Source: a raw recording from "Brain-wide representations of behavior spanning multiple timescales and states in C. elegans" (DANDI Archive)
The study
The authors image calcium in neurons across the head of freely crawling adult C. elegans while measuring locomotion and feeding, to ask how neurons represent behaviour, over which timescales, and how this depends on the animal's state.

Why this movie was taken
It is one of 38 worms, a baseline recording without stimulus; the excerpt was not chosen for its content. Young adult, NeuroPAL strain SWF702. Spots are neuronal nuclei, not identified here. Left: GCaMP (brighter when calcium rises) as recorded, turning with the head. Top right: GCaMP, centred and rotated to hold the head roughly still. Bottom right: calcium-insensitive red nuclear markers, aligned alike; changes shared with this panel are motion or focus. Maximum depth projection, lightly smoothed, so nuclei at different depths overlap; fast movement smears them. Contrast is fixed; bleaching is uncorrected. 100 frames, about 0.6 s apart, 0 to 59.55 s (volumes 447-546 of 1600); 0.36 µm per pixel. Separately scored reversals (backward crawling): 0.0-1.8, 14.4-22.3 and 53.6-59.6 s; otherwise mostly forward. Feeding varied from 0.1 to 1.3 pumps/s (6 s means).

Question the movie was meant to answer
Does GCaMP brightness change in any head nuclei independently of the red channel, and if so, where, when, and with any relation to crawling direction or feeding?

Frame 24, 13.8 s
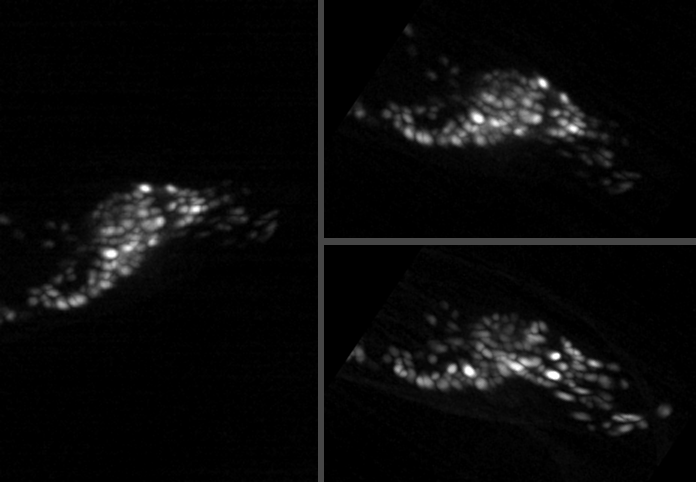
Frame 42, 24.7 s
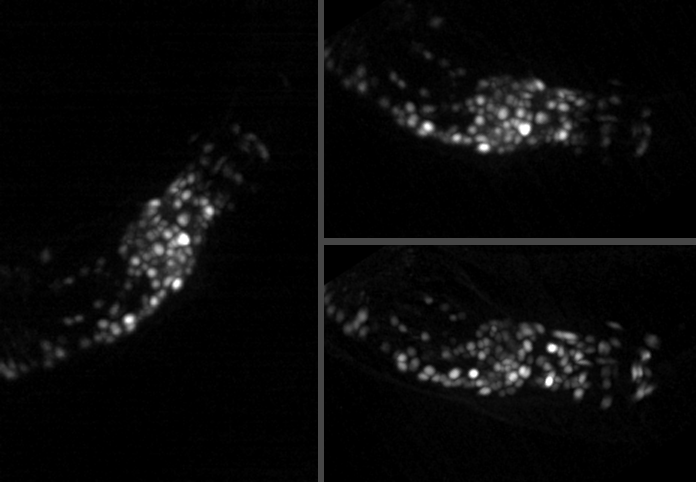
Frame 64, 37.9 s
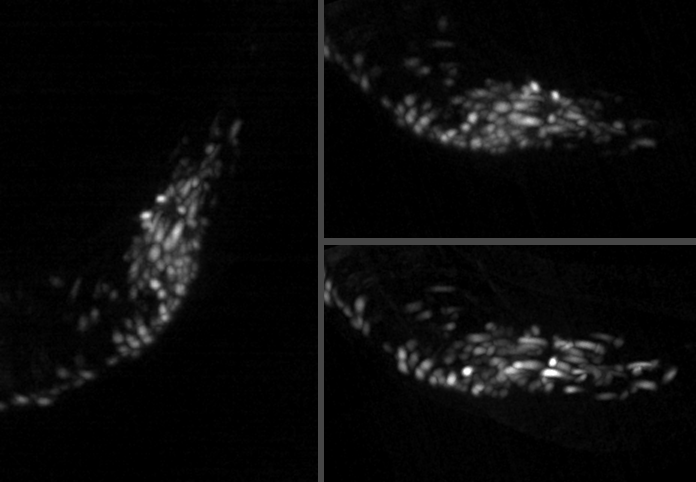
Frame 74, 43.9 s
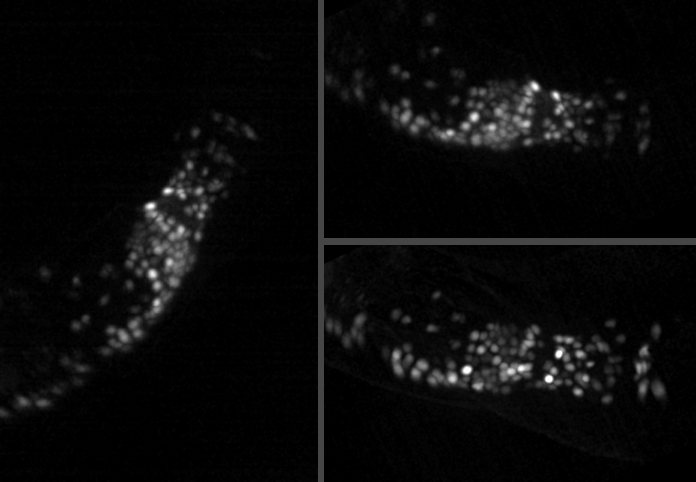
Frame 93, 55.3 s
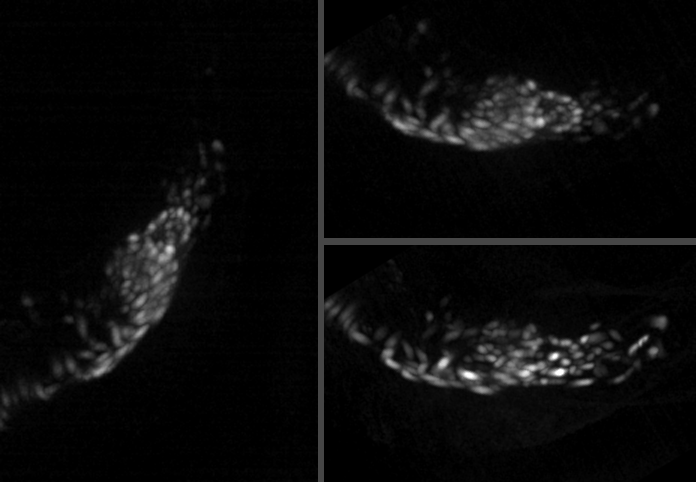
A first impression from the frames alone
The two main forward nuclei switch off in opposite order at two reversals. Seen: at 15.0 s, just after the second reversal starts (scored 14.4 s), the dorsal-edge nucleus has already lost its lead while the rear-cluster nucleus is still among the brightest. At 54.1 s, just after the third reversal starts (scored 53.6 s), the dorsal-edge nucleus still stands out while the rear-cluster nucleus has lost its lead, and earlier notes put the start of its decline near 52 s, when speed was close to zero. Note 9 gives only about a one-third dorsal-edge loss by 54.7 s, whereas my summary said it halved within about a second of the start. The frames fit the note better, so that summary claim needs remeasuring. Inference: the forward state may not collapse as one unit. A reversal preceded by slowing may silence one cell first (perhaps speed-linked), and an abrupt reversal the other (perhaps linked to the command to reverse). There are only two events, and crowding or smearing could distort either.

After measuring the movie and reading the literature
Swapped switch-off order of two cells not shown
As this worm began backing up, two nerve cells that glow during forward crawling both dimmed; one appeared to dim first in one of two reversals and they dimmed about together in the other, and correcting for shared red-channel dimming removed the first lead, so a swap in order is not shown.

The claim needs D first at one reversal and R first at the other, under one measure, with motion and optics removed. It does not pass. In raw GCaMP, D leads at 1 of 2 reversals and R at 0 of 2. After dividing D by its red marker, neither clearly leads at the second, and R leads at the third by 1 of 3 measures. R has no usable red signal, so the full test cannot be run on this movie.

Two nuclei that are bright in forward crawling, one on the dorsal edge behind the nerve-ring gap (D) and one at the rear of the cluster (R), were followed by hand. Both lose more than half their raw brightness at both reversals, as forward-active neurons do.

At the second reversal the first reader saw correctly. D drops from 846 to 581 by 15.0 s while R stays the brightest nucleus. Raw lags are 1.3-2.3 s, all above zero. But D's red fell in the same seconds, and its green/red ratio reaches halfway only 2.0 s after onset; the lag to R then spans zero in 3 of 3 measures. R was clipped beforehand, and treating clipped pixels as censored cuts the gap between halfway points to 0.3 s.

At the third, the observation fails. At 54.1 s R is brightest (537) and D second (495). D only looks prominent because it stands alone on a dark edge. Both were roughly half down at onset, and raw lags are near zero. Red-normalised lags lean to R first by 0.5-1.0 s, the strongest evidence against calling it a tie. Shifts of 2 s injected into R were recovered in 3 of 3 measures, so a 2 s raw swap would have been seen.

The depth projection can mix R with a nucleus above or below it, and the clipped display delays its apparent fall; either could produce the raw lag. The 60 s excerpt offers only two usable onsets. The proposed cause, one cell tied to speed and the other to command, is untested: velocity is available only as 3 s means.

The nearest paper opened reports RID decay correlating with deceleration, and another reports neurons active at some reversals and not others. The source paper could not be opened. In another worm (387), unverified candidates gave R first once and a same-frame fall once; two further movies were not testable. Nothing new is established.

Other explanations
1. True order reversal: needs D first at 14.4 s and R first at 53.6 s under the same measure. Raw: 3 of 3 and 0 of 3. D red-normalised: 0 of 3 and 1 of 3. A lag of up to about 1-2 s either way is not excluded. About 15%.
2. D's raw lead at 14.4 s is optical (head roll, depth, light path): its red falls with its green and the lead vanishes within error after division. The ratio itself still falls from 2.09 to 1.21, so a calcium fall is real. About 50% for most of the lead. Against: the ratio is noisy, and neighbours may enter the red peak.
3. R's late fall is overlap in the depth projection: R holds a shelf at 0.54-0.64 of its range from 15.0 to 16.8 s, as a second nucleus behind it would give. About 25%.
4. Saturation delays R: censoring shrinks the lag to 1.3 s [0.2, 2.9], and the model-free crossing gap to 0.3 s. It contributes.
5. Smear at 51.7 and 52.9 s: those frames were dropped from the lag fits and raw lags stay near zero.
(2-4 may act together.)

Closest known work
Nearest: PMC5120884 (opened by passage): RID calcium is low in reversals, rises in forward movement and falls after forward-to-reverse switches, the rate of decay correlating with deceleration (p<0.006). Same: a forward-active cell whose fall tracks slowing. Differs: one identified neuron; no order against a second cell.
PMC6892467 (opened by passage): repeats the RID fall and its correlation with speed; same difference.
PMC8439659 (opened by passage): in moving worms some neurons contribute to certain reversals and not others. Differs: decoder weights, not switch-off order.
PMC8570696 (opened by passage): AIY, RIB and AVB forward-active; RIM tyramine inhibits AVB. Differs: no order in the passages read.
PMC7014571 (opened by passage): RIB forward-active and implicated in speed control. Differs: no order in the passages read.
Left as new: nothing established; a variable lag between two forward cells would be, if shown.

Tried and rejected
First-pass sigmoid fits to D's ratio and red trace were too loose to use; bounded fits and crossings were used instead. Free Gaussian volumes were too noisy under smear. Red normalisation of R failed because neighbours dominate (about 130 to 480 between frames). D's early sag at the third reversal (80% crossing -2.3 to -3.2 s raw, against -1.5 to -2.7 s for R) might suggest D first, but its red sags too and the ratio crosses 80% at -1.2 s, so it was not claimed.
Other movies: in 360 the head was smeared or leaving the frame and no pair could be picked; in 391 none stood out. In 387, at 6.6-7.8 s R fell 1077, 922, 738 while D went 610, 627, 565, then 425 at 9.0 s; at 44.5-45.1 s both fell (R 1057 to 817, D 447 to 338). R is near the display ceiling and D dim there; one misplaced D point (4.2 s, value 98) was ignored. No red check was made in 387.
Not possible here: tracked 3D traces over 1600 volumes, neuron identity, frame-by-frame velocity, and a deceleration test over many reversals.

